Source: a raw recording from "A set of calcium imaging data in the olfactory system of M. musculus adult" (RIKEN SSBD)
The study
Two-photon GCaMP imaging in living adult mice, at several stages of the olfactory system, comparing activity during nasal airflow (natural breathing, artificial sniffing or continuous flow) and during odors at several dilutions.

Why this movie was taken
It is one trial of a series pairing guaiacol 1:1000 or acetophenone 1:100 with periodic or continuous airflow. Here the labels indicate acetophenone 1:100 with continuous airflow instead of sniff pulses; the odor itself may be pulsed. The signal is from olfactory bulb mitral/tufted cells (dendrites in glomeruli, inferred); GCaMP variant not recorded. Both panels show the same 509 x 24 µm strip. Top: fluorescence in gray, fixed contrast. Bottom: dF/F against the mean of 47-52 s, blurred (black no change, red +30%, yellow +80%, white +150% or more, blue -25%, cyan -50%). Frames are 0.106 s apart, each the mean of 3 scans, covering 47.0 to 68.8 s of a 76 s recording. Stimulus times are not recorded; odor onset near 54 s is inferred from signal timing in sampled trials of the series. No motion or bleaching correction, so movement or focus drift can mimic signal changes.

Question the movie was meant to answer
Does fluorescence along the strip change around the inferred odor time under continuous airflow, and if so where, in which direction and with what time course?

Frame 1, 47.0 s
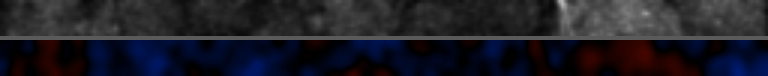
The strip crosses the input-output layer of a living mouse's olfactory bulb, where the GCaMP signal probably comes from mitral and tufted cell dendrites tufted inside glomeruli. From other work, each glomerulus collects axons of sensory neurons expressing one odorant receptor; their glutamate depolarises the tufts, calcium enters and GCaMP brightens, while periglomerular and granule cells inhibit the same circuit. Normal sniffing delivers odor in pulses and also drives sensory neurons mechanically. Continuous airflow removes that rhythm, so this trial asks what acetophenone does to mitral/tufted calcium without sniff-locked drive: excitation in some glomeruli, suppression in others, or no change.

At this moment, well before the inferred odor time, the tissue appears to be at rest. Several rounded, mottled domains separated by darker gaps are probably neighbouring glomeruli. One stands out with higher resting fluorescence and a sharply bright edge, which could mean denser indicator, more tonic calcium or simply better focus. It sits slightly above its own pre-odor mean, while patches elsewhere sit slightly below theirs. These weak, mixed deviations fit spontaneous or airflow-driven fluctuation, but noise and brain movement could produce them too, so no glomerulus can yet be called active.

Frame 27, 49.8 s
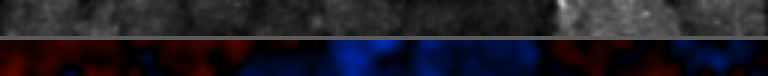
Individual glomeruli show small, brief rises in calcium before any odor is expected. The brightest glomerulus goes first, rising to about 10% above its mean near 47.7 s and fading by 48.4 s. The middle glomerulus starts about 13% below its mean at 48.3 s, rises to about 11% above by 48.7 s, slips back to baseline, rises again to about 14% between 49.0 and 49.5 s, and is 10% below by 49.8 s. Each rise fills one rounded domain and stops at its border while its neighbours only flicker, and the bright edge and small puncta stay in place, so brain movement is an unlikely cause.

In other work, mitral and tufted cells of one glomerulus share receptor input and are coupled by gap junctions between their tufts (PMC3459005), so they can burst together; spontaneous or airflow-driven input probably triggered these bursts. The middle glomerulus's low values need not mean inhibition, because its bursts raise the baseline mean.

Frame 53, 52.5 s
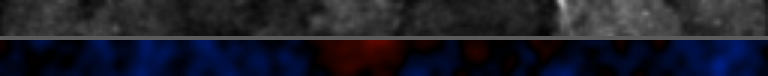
Individual glomeruli keep bursting on their own before the inferred odor time, and not in step with each other. The middle glomerulus is the most active: it rises to about 10% above its mean at 50.2 s, again at 50.7-51.0 s, briefly at 51.4 s and once more at 52.2-52.4 s, dipping 5-10% below it in between. The tissue between it and the brightest glomerulus rises about 9% at 50.7 s, and its neighbour on the opposite side rises about 11% at 51.1 s. Each rise largely respects its domain's border and fades within about half a second.

Tissue movement or a common airflow pulse should shift many domains together, so the staggered timing points to local circuit activity. Probably the mitral and tufted tufts within each glomerulus recruit one another briefly, then repolarise while calcium is cleared. The order does not show a travelling wave. Dips between bursts could reflect inhibition, but are too shallow to tell. This ongoing bursting sets the background an odor response must exceed.

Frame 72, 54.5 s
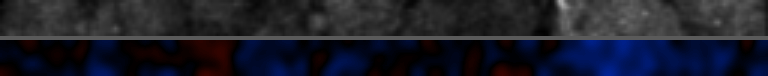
Acetophenone has not yet produced a recognisable response in the mitral/tufted tufts; the strip passes the inferred onset near 54 s still in its spontaneous mode. The middle glomerulus makes one more brief burst, about 9% above its mean at 52.8 s, and is back at or slightly below it by 53.1 s. Activity then appears weakly elsewhere: a domain farther from the brightest glomerulus rises about 7% at 53.1 s, and the tissue between the middle and brightest glomeruli about 5% at 53.6 s. The middle glomerulus's bursts since 48.7 s are spaced irregularly, roughly 0.5 to 1 s apart, which argues against a regular breathing-like drive.

The brightest glomerulus is the one to watch. It dips about 10% at 52.7 s, returns close to its mean by 53.3-53.9 s and sits about 10% below it again at 54.5 s, while its sharp edge stays in place. Odor-evoked inhibition by periglomerular cells could begin this way, but a similar dip preceded 54 s, so only a sustained fall would support suppression.

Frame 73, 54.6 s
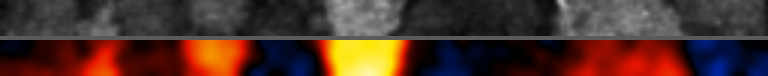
Acetophenone probably now reaches the receptor neurons: several glomeruli are excited together, unlike the staggered bursts before. Within about 0.1 s the middle glomerulus goes from near baseline to roughly 95% above it, many times its largest spontaneous burst. On the side away from the brightest glomerulus, one domain rises about 50% and a narrow one beyond it about 30%, and the brightest itself swings from 10% below its mean to roughly 20% above. Its earlier dip was therefore not the start of lasting suppression.

The rises stop at glomerular borders and the brightest glomerulus keeps its sharp edge in place, so movement is unlikely. Near-simultaneous onset points to shared sensory input rather than spread between glomeruli. Probably synchronous receptor-axon glutamate release depolarises the tufts, with differing strengths reflecting each receptor's sensitivity. A pressure step at valve switching is an unlikely main cause: in matched guaiacol trials onset comes at about the same time, yet the brightest glomerulus is not excited. Intervening domains and the region beyond the brightest glomerulus stay within their earlier fluctuations, so lateral inhibition is not shown.

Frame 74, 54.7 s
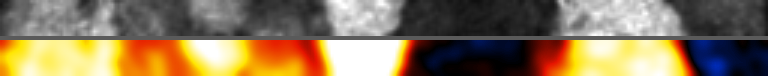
The odor-evoked excitation is growing steeply and recruiting more glomeruli, as expected if acetophenone drives many receptor types at this concentration. Within about 0.1 s the middle glomerulus passes 150% above its mean, where the scale clips. The brightest climbs to roughly 130%, as does the domain that was already at 50%, and the domain at the strip's far end goes from near baseline to about 120%. That later jump suggests latencies differing by about a frame, probably because less sensitive or less strongly driven receptor axons take longer to depolarise their tufts.

The two domains between the responders on that side, near baseline a frame ago, now rise about 50%, so they too are joining late; some of this may still be blurred or out-of-focus light. The tissue between the middle and brightest glomeruli stays near baseline, although it burst spontaneously earlier, so the excitation is selective. Beyond the brightest glomerulus, calcium is only about 6% low, no more than its spontaneous dips, so no lateral inhibition is evident there yet.

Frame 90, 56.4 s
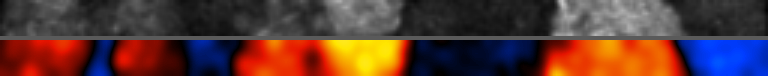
Acetophenone now evokes different time courses in neighbouring glomeruli. Three respond with one smooth transient: the middle glomerulus stays above 150% until about 55.6 s and falls to about 75%, the far-end domain falls from over 140% to about 20%, and the domain that rose early with the middle one drops from about 135% to slightly below baseline. In other work, strong odor turns inhalation-locked glutamate input into a rapidly adapting signal (PMC8059884), so fading receptor drive could explain these losses, with local inhibition adding to them.

The brightest glomerulus instead pulses every 0.6 s, between roughly 40-80% and 150%, with low points at 55.3, 55.85 and 56.4 s. The middle's other neighbour pulses almost in step, and a small domain farther out at the same rate but about 0.1 s later, nearly silent between pulses. No such rhythm preceded the odor, so pulsed odor delivery is a likelier drive than breathing. Fixed borders make movement unlikely.

Beyond the brightest glomerulus, calcium is at baseline at 55.0 s, falls abruptly from 55.2 s and stays 20-25% low. This supports suppression, through local inhibition or reduced receptor input, although local focus drift remains possible.

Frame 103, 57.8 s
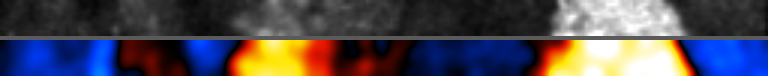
Acetophenone now splits the glomeruli into adapting and sustained responders, the sustained ones following a common 0.6 s rhythm with fixed differences in timing. The middle glomerulus falls from about 75% to under 10% above its mean, and the far-end domain drops from about 20% above to 16% below. The brightest glomerulus still swings between about 50% and 150%, so falling odor alone cannot explain those losses; adaptation, weaker receptor drive or growing inhibition probably contributes.

The brightest glomerulus is low at 56.4, 57.1 and 57.6 s and peaks at 56.65, 57.3 and about 57.9 s. The middle's other neighbour, less strongly driven, peaks about 0.05 s later. The small domain peaks near 56.8 and 57.4 s at about 85-100%, roughly 0.1 s behind the brightest on each pulse, and is almost silent at 57.2 and 57.8 s. Slower receptor input or delayed release from inhibition could set this lag. A thin process crossing the neighbour pulses with that neighbour, so it is probably one of its own dendrites.

Beyond the brightest glomerulus, calcium stays about 20-25% low, strengthening the case for suppression.

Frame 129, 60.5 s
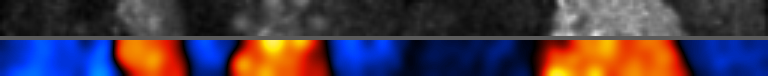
Acetophenone keeps three glomeruli pulsing while their surroundings sit at or below baseline. The brightest glomerulus makes a pulse every 0.6 s, peaking at about 57.9, 58.5, 59.1, 59.7 and 60.3 s, each still 130-140% above its mean, with troughs near 30-35%. The middle's other neighbour reaches about 100% on each pulse. The small domain rises to 85-95% each time, about 0.1 s after the brightest, and falls almost to baseline in between. Steady peaks over five pulses show little further adaptation, and the constant delay suggests a stable difference in receptor latency or in how inhibition shapes each response. Odor delivered in pulses would produce this rhythm.

The middle glomerulus completes its decline, from just under 10% above its mean through baseline near 58.2 s to 15-20% below, with only faint ripples at the pulse rate. Its tufts therefore get little net drive from pulses that still excite others, probably because receptor input has adapted or inhibition has overtaken it. The far-end domain stays about 25% low. Focus drift could contribute to these deficits.

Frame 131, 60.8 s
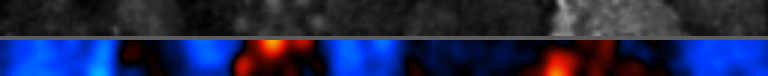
The three remaining excited glomeruli lose calcium together, suggesting that the drive they share has stopped. Within about 0.2 s the small domain falls from roughly 45% above its mean to baseline, the middle's other neighbour from about 55% to 12%, and the brightest from about 50% to near baseline, its lowest level since the odor response began. On the 0.6 s rhythm the brightest should already be climbing by now; instead it falls past the 30-35% at which its recent troughs ended. A missing pulse in all three points to less receptor input, probably odor offset, rather than inhibition of one glomerulus.

Calcium lingers at about 40% along the brightest glomerulus's sharp edge and in a compact spot within the neighbour, while the neighbour's thin process fades with its glomerulus. The spot may be a cell body or thick dendrite, where calcium is cleared more slowly than in fine tufts. Beyond the brightest glomerulus, calcium slips from about 15% to 24% below its mean, so suppression or a slight focus change may contribute, although borders stay fixed.

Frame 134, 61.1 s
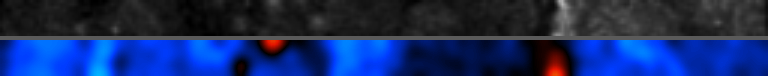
Mitral/tufted tufts in the three remaining excited glomeruli now drop below their pre-odor calcium level, so the shared fall becomes an undershoot. The brightest glomerulus declines steadily over about 0.3 s, from near baseline to 25% below; the small domain reaches about 20% below and the middle's other neighbour about 10% below. Losing the odor-evoked part of the drive alone should return tufts to about baseline, so lingering inhibition or loss of their tonic input and firing probably pulls them lower. Another pulse was due by about 60.9 s and has not come, which fits odor offset.

Tissue between the middle and brightest glomeruli stays within about 10% of baseline, and the region beyond the brightest recovers slightly, arguing against uniform dimming; local focus drift remains possible. Only the sharp edge and the compact spot in the neighbour stay raised, by roughly 10-25%, and fade slowly, consistent with slower calcium clearance there.

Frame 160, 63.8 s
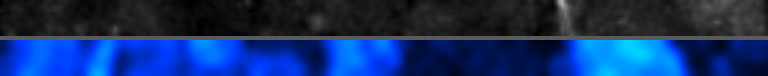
The mitral/tufted circuit has entered a long post-odor silence. No pulse returns over nearly 3 s, several times the 0.6 s interval, so the collapse near 60.8 s was probably odor offset.

The brightest glomerulus deepens its undershoot from about 25% to 40% below its mean by 62.5 s, then holds there, filling a domain with a sharp far border. Such a large, lasting deficit in a strongly driven glomerulus fits persistent inhibition, after-hyperpolarisation or loss of tonic receptor drive; these frames cannot separate them. The middle and far-end glomeruli stay almost 30% low, with no sign of the middle one's spontaneous bursting resuming. The small domain reaches its low of 28% near 61.7-62.2 s and then begins a slow climb.

Beyond the brightest glomerulus, calcium recovers from about 15% low to within roughly 5-13% of baseline. This opposite movement argues against uniform focus drift and supports odor-linked suppression there that is now lifting. The last raised calcium, in the neighbour's compact spot and along the sharp edge, is gone by about 61.7 and 62.1 s, consistent with slower clearance there.

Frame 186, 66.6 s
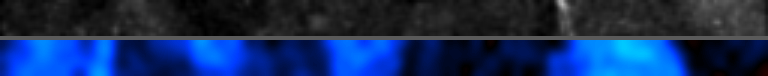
The post-odor silence is lifting, but unevenly among the glomeruli acetophenone excited. The small domain that pulsed through the odor recovers slowly, from about 22% below its mean at 63.8 s to 16-20% below at 65-66 s and 10% below by 66.6 s. The middle's other neighbour, also a pulsing responder, moves from about 18% to 10% below over the last second of this stretch. Returning tonic input or fading inhibition probably lets calcium recover in them.

The other responders barely change. The brightest glomerulus remains about 40% low, and the middle, the far-end domain and the early responder near the middle one stay close to 30% low without a clear burst. More than 5 s after the drive collapsed, this lasting deficit probably reflects persistent inhibition, lost tonic receptor drive or slow after-hyperpolarisation. Missing bursts alone seem too small to explain the brightest glomerulus's loss.

Beyond the brightest glomerulus, calcium comes within 5% of baseline, so suppression there ended much sooner. Landmarks hold position, but local focus drift remains possible.

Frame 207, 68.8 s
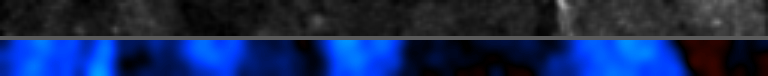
Recovery continues in some of the glomeruli that acetophenone excited, while others stay silent. The small domain and the middle's other neighbour, which both pulsed throughout the odor, are now only about 5-10% below their pre-odor mean. The brightest glomerulus, still the deepest, eases from about 39% to 30% below. The middle and far-end glomeruli, whose responses faded early, stay 27-30% low with no sign of recovery or of the middle one's earlier bursting, 8 s after the shared drive collapsed. Between the middle and brightest glomeruli calcium touches about 4% above its mean at 68.4 s, too little to count as a returned spontaneous burst. Beyond the brightest, it is at baseline or up to 5% above, so suppression there is over.

Such different recoveries among neighbours argue against bleaching or a global state change. They fit a glomerulus-specific cause: lasting inhibition, lost tonic receptor input or slow after-hyperpolarisation, which calcium alone cannot separate. Full recovery of the deeper deficits is not seen in this clip.

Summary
In each olfactory bulb glomerulus, sensory axons carrying one receptor type excite mitral/tufted dendrites while local interneurons inhibit the circuit; GCaMP reports the resulting calcium. From 47 to 54.5 s, single glomeruli burst briefly and independently, by about 10-15% of their pre-odor mean. At 54.6 s several rose within one frame, and by 54.7 s the middle glomerulus passed 150%, probably because acetophenone drove many receptor types. Responses then diverged. The middle and far-end glomeruli and one domain near the middle gave a single smooth transient that fell below baseline between about 56.3 and 58.3 s. The brightest glomerulus, the middle's other neighbour and a small domain pulsed every 0.6 s, about ten times, the small one about 0.1 s behind the brightest. Tissue beyond the brightest glomerulus fell 20-25% from 55.2 s. Near 60.8 s the next pulse failed in all three, probably at odor offset, and they undershot. The brightest sank about 40% below its mean by 62.5 s. By 68.8 s the small domain and the middle's other neighbour had nearly recovered, tissue beyond the brightest was at baseline, and the other responders remained about 30% low.

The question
Yes: fluorescence changes strongly close to the inferred odor time, starting at 54.6 s. Excitation fills distinct glomeruli; it is transient in three (the middle, the far-end and one near the middle) and lasts about 6 s, in 0.6 s pulses, in the brightest and two other domains. Tissue between the middle and brightest glomeruli changes little. The region beyond the brightest falls from 55.2 s and later recovers; strong responders undershoot from 61.1 s, some to the end. Fixed borders argue against movement, but focus drift could affect the smaller decreases. A replicate trial repeats this pattern, and guaiacol under the same airflow excites a different set at about the same time, so odor identity matters and a pressure step is an unlikely cause. Stimulus times and a no-odor trial are still missing.

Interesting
1. The middle, far-end and brightest glomeruli stay about 27-34% low 8 s after the collapse, while two other strong responders nearly recover. In a matched trial with periodic airflow the brightest glomerulus resumes following the airflow within about 2 s, so it can still be driven; lost tonic input is therefore a good candidate beside inhibition or after-hyperpolarisation. I am fairly sure of the deficit, unsure of its cause. Image receptor-axon calcium and mitral/tufted calcium together, with longer recordings and GABA receptor blockers.

2. Three glomeruli pulse at 0.6 s under continuous airflow, with no such rhythm before or after the odor. The odor itself was therefore probably pulsed, though no record confirms it. The small domain's 0.1 s lag behind the brightest holds across pulses and in the replicate, so confidence in it is high; whether receptor latency or inhibition sets it is open. Record odor concentration and respiration.

3. The middle, far-end and early-responding domains do not follow the acetophenone pulses but do follow guaiacol pulses. Strong odor can turn inhalation-locked glutamate input into an adapting signal (PMC8059884), so their fading probably reflects intense drive rather than a fixed property of the glomerulus. A dilution series would test it. In other work most mitral/tufted suppression is also accompanied by reduced glutamate (PMC8059884), so the dip beyond the brightest glomerulus need not be direct inhibition of the tufts.

